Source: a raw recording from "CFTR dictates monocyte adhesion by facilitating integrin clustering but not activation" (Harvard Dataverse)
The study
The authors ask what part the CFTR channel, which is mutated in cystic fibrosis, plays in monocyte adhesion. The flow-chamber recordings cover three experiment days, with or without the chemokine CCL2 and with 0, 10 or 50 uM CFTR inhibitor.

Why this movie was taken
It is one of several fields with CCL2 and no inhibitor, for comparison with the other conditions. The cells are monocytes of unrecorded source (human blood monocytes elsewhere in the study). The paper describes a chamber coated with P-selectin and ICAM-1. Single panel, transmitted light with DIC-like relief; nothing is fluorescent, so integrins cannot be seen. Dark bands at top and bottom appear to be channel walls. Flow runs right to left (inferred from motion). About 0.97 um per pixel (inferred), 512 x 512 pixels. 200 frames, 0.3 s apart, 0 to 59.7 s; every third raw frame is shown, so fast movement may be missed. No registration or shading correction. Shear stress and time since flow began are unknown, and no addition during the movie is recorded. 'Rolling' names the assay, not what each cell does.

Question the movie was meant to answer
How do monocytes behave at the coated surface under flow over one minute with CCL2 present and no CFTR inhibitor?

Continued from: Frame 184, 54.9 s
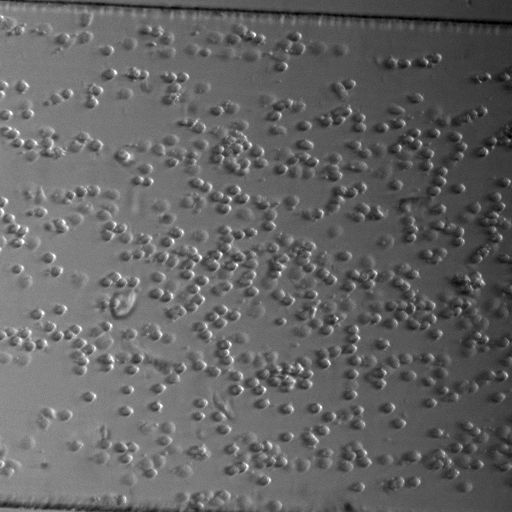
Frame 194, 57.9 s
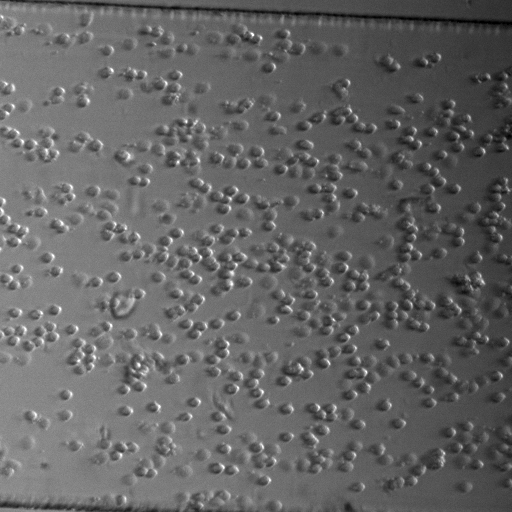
The resident group in the lower field outlasts the clump that ran over it, again separating monocytes by grip. That clump creeps at first, then leaves after 55.5 s. The bright group it covered is back in view with the same form and position as before, so its surface bonds probably withstood the collision; only one neighbouring cell rolls slowly on. The clump travels in lurches of roughly 15–40 µm within 0.3 s, reaching about 100 µm/s, and in the gaps, for example at 55.8–56.1, 56.4–56.7 and 57.0–57.3 s, it almost stops beside residents. It covers some 145 µm while staying together. Such stop-and-go fits contacts that catch and break in turn, and crowding or renewed P-selectin bonds could both supply them.

Above the centre, the rosette averages only about 15 µm/s and loosens among residents by 57.9 s, leaving several cells side by side in its wake. Near the upper wall, part of a chain folds onto its leading cell as its trailing pair holds; nearby singles range from stationary to about 4 µm/s. The durable upstream rosette still resists flow, so strong adhesion remains local rather than general.

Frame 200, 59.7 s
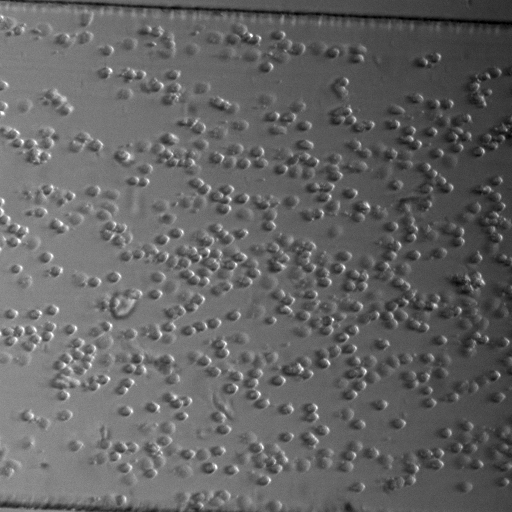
The travelling clump passes over held monocytes and probably leaves only one or two of its own behind. Two singles at its 57.9 s position had been there before it came: one held, the other rolling slowly until the two touch by about 58.2–58.5 s. The clump runs about 20 µm downstream by 58.2 s, then slows to roughly 25–50 µm/s as it meets a held cluster of about eight. It drapes along their downstream and lower edges as a curved chain, whose lower end is smearing with fast motion at 59.7 s. The residents keep their places, so contact with them probably brakes the clump as much as any new coating bond does.

Nearer the upper wall, a small group advances about 30 µm, mostly by 58.5 s, then nearly stops, while isolated singles creep at about 1 µm/s or hold. The durable upstream rosette has not moved.

Over this minute, monocytes with CCL2 and uninhibited CFTR show lasting hold, slow rolling and repeated release, without uniform arrest. The field still gains roughly 15% in cell number, so capture and retention outpace loss. Held cells fit integrin–ICAM-1 adhesion, but crowding confounds many stops, and CFTR's contribution needs the inhibitor fields.

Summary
Monocytes on this coating are held or released by the balance between flow drag and their bonds. P-selectin–PSGL-1 probably supports rolling, and CCL2-activated integrins on ICAM-1 may support firm hold. The surface is already crowded at 0.0 s, so the first capture was not recorded. About two-thirds of the bodies present then are still in place at 59.7 s, while others creep at about 1–4 µm/s throughout. The number on the surface rises by roughly 15%.

Clumps dominate the fast movement. Some are braked from fast flow: one crosses about 300 µm between 6.9 and 7.2 s, then slows to about 15 µm/s. A raft arrives by 14.1 s, deforms on held cells and is split by 19.2 s. Later clumps stall against residents and then release: at 24.6 s, at 33.3 s, near 47.7 s, and after 50.4 s with a jump of about 75 µm in 0.3 s. Some residents withstand these collisions, though others were probably swept away around 27 s. By 59.7 s a clump drapes around held cells as a chain. One upstream rosette stays in the same place throughout. I saw no shift of the whole population toward arrest.

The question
The movie answers this partly. With CCL2 and uninhibited CFTR, monocytes show lasting hold, slow rolling and repeated stop-and-release, with a net gain of cells. Comparing 0.0, 19.8, 33.9, 47.1 and 59.7 s shows individual cells and the upstream rosette keeping their positions; the 5.4, 40.2 and 59.7 s intervals show creeping singles, and 50.1–52.5 s shows a stalled clump releasing.

Firm hold for a minute is clear, but its molecular basis is not. Integrins are invisible, many stops follow collision with residents, and shear and prior attachment time are unknown. Immobilised P-selectin can itself activate β2 integrins, as shown in neutrophils [PMC9692129], so hold need not report CCL2. A second CCL2 field also gained cells, about 20%, whereas a field without CCL2 and one with CCL2 plus 50 µM inhibitor lost about 15–20%. These are one or two fields per condition with unequal crowding and unknown perfusion times, so this is a lead, not evidence that CCL2 or CFTR caused the difference.

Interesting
1. Clumps often outrun nearby singles and move in lurches with near-stops between them (41.4–42.9, 50.4–51.6, 55.5–57.9 s). They may catch more drag per surface bond and hang on a few contacts. I am confident of the behaviour, but only moderately of the cause. Tracking speed against clump size at several shears, with footprint imaging, would test it.

2. Cell–cell contacts stretch, fold into chains and re-round (34.8–35.4, 44.7, 54.9 s), suggesting flexible links. I am confident they cohere. L-selectin–PSGL-1 is a guess: it links mouse neutrophils into unstable rolling clusters when L-selectin bonds are abnormally long-lived, but most wild-type neutrophils rolled singly [PMC5437312]. Aggregation before loading or sticky debris could also explain it. Blocking L-selectin or PSGL-1 on the monocytes, and adding DNase, would help; because PSGL-1 blockade also affects rolling, pre-formed clumps should be tested in suspension.

3. Blurred discs keep their places across the minute while clumps pass. They could be spread, damaged or differently attached monocytes, or cells on another chamber surface. I am confident they are stationary but unsure of their identity. Focal stacks with viability and membrane dyes would distinguish these, and show whether counting them inflates apparent adhesion.

